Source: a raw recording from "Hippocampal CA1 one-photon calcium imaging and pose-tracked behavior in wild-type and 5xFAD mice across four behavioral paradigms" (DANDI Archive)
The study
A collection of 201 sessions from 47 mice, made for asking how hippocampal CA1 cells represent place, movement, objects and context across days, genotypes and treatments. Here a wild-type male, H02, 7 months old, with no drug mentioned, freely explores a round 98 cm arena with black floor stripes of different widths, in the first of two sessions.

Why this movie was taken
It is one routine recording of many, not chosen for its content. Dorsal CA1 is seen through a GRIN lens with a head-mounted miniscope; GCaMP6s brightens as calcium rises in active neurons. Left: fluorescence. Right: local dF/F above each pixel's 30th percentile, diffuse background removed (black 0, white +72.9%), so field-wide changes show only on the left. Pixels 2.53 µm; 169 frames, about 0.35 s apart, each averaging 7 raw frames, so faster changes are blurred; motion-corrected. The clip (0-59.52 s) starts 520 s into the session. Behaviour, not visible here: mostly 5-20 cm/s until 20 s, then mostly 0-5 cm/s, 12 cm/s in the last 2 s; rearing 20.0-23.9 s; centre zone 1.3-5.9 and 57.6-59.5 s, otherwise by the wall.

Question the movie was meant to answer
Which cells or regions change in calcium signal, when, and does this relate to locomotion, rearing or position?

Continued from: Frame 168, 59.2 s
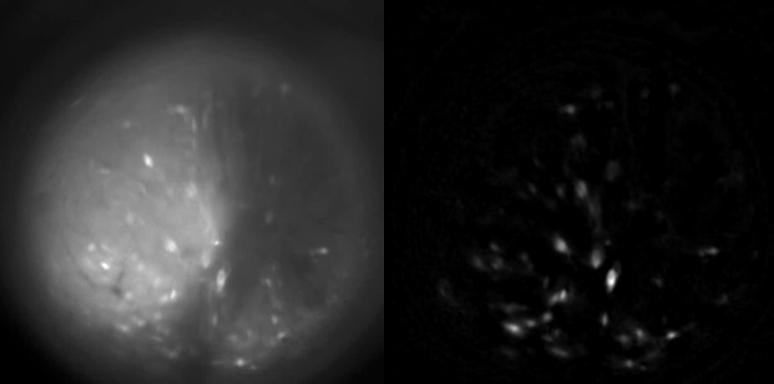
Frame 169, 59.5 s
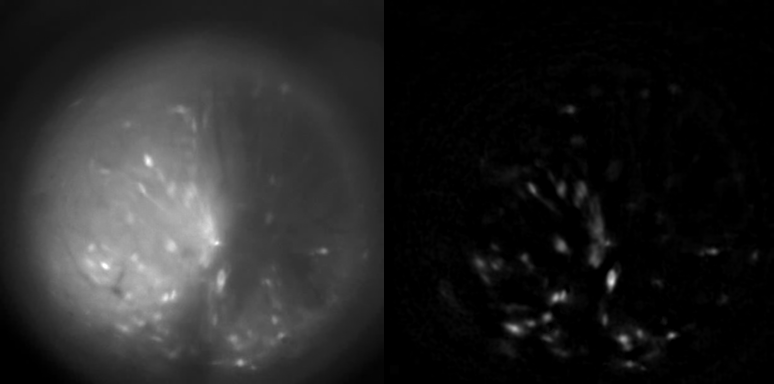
CA1 recruits several neurons and their processes near the upper border as the clip ends, with the mouse in the centre and moving at about 12 cm/s. Within one frame interval an elongated bright-half soma brightens with a thin tail running toward the border, probably its apical dendrite filled by back-propagating spikes. An oval neighbour joins it, and calcium spreads through a broad band of streaks along the border, probably several dendrites and neuropil sharing input. Ripples occur mainly during stillness in other work, so shared excitation during movement is likelier here.

Recruitment is selective: the strong border neuron and an inward soma dim slightly, while one dim-half rim cell rises as its neighbour weakens. A uniform brightness change cannot explain this, though a small focus shift might add to the streaks.

The clip shows constant turnover of active cells during both running and slow movement, but place, speed and rearing responses would need many repeated visits to separate.

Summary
CA1 neurons, probably mostly pyramidal cells, fire sparsely, and each burst of spikes admits calcium that GCaMP6s reports as a fast rise and slower decay. Throughout the minute, activity passed between small groups, typically about 10 of roughly 110 detectable cells at a time, and many cells fired more than once. During faster movement (0-20 s), the initial rim group faded and border and bright-half cells took turns, with a shared onset at 16.3 s. A rim group flared at 19.5-20.2 s, as rearing began, then other cells took over. After the rear, a tight bright-half cluster dominated (26.2 s).

Firing continued during slow movement. Two border somata and their probable dendrites fired from 33.3 and 34.0 s, followed by broad co-activation at 36.1-36.8 s that ran down by 39.7 s. Several sites fired in turn at 46.1-46.8 s. One border neuron, active then, surged at 50.0 s, fired again near 54 s and was still active at 59.5 s, when nearby cells and processes joined it. Selective excitation and inhibition probably produced this turnover; thin processes usually lost calcium before somata.

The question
The movie answers this partly. It clearly shows which cells changed and when: the bright-half cluster at 26.2 s, the border pair and a line of dim-half rim cells at 35.8 s, a bright-half chain at 49.2 s, and mixed border and rim activity at 59.5 s.

For most cells it shows no link to behaviour. The number of active cells did not follow speed. The rim flare around 20 s partly preceded rearing, other rim flares occurred without it (28.3 s), and there was only one rearing bout. One border cell fired both in the centre (2.8 s) and by the wall (9 s), and the second centre visit did not reactivate the first visit's set. The mouse's exact path is not visible, so place coding cannot be tested.

A few cells are candidates for a link to locomotion. A far-rim cell, a dim-half cell and the isolated dim-half cell were lit while the mouse ran, went dark after it stopped and brightened again in the last 2 s (correlation with speed 0.86, 0.82 and 0.72). In a recording of the same field a week later, the first two again followed running (about 0.6) but the isolated cell did not clearly. The number of such cells in one clip is no more than chance, so this is a lead and not a result. Interneurons are possible, since in other work parvalbumin and somatostatin cells in CA1 increase with running (PMC10808551).

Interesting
1. One border neuron surged within a frame interval at 49.6-50.0 s, with bright fine processes around it, and stayed elevated for about 9 s, with renewed firing near 54 s. It had already fired strongly at 46 s, and at least two neighbours overlap it. This could be repeated bursting or a dendritic plateau. I am confident of the prolonged signal but not of its mechanism. Unaveraged frames, source separation and voltage imaging would help; tracking the cell on later visits could test for a new place field.

2. Separated cells started together at 16.3 s, while the mouse was moving, and at 36.1 s, while it was slow: nine and ten cells in one frame, against at most eight in most time-shuffled controls. The firing at 46.1-46.8 s did not exceed chance. Ripples could explain the slow event but less easily the moving one, so other shared input is possible. Confidence is moderate for co-activation, low for ripples. Simultaneous field-potential recording would test it.

3. The long axes of cells and processes away from the field edge converge on one region, low on the border, and not on the lens centre. Dendrites seen side-on in tilted tissue could cause this. Cells near the field edge are instead drawn out along the rim, as lens astigmatism would do (known for such lenses, PMC12048154), and border somata look about 30 by 50 µm, larger than expected. Confidence is moderate for the pattern, low for its cause. Focal stacks, lens calibration and histology would distinguish these.

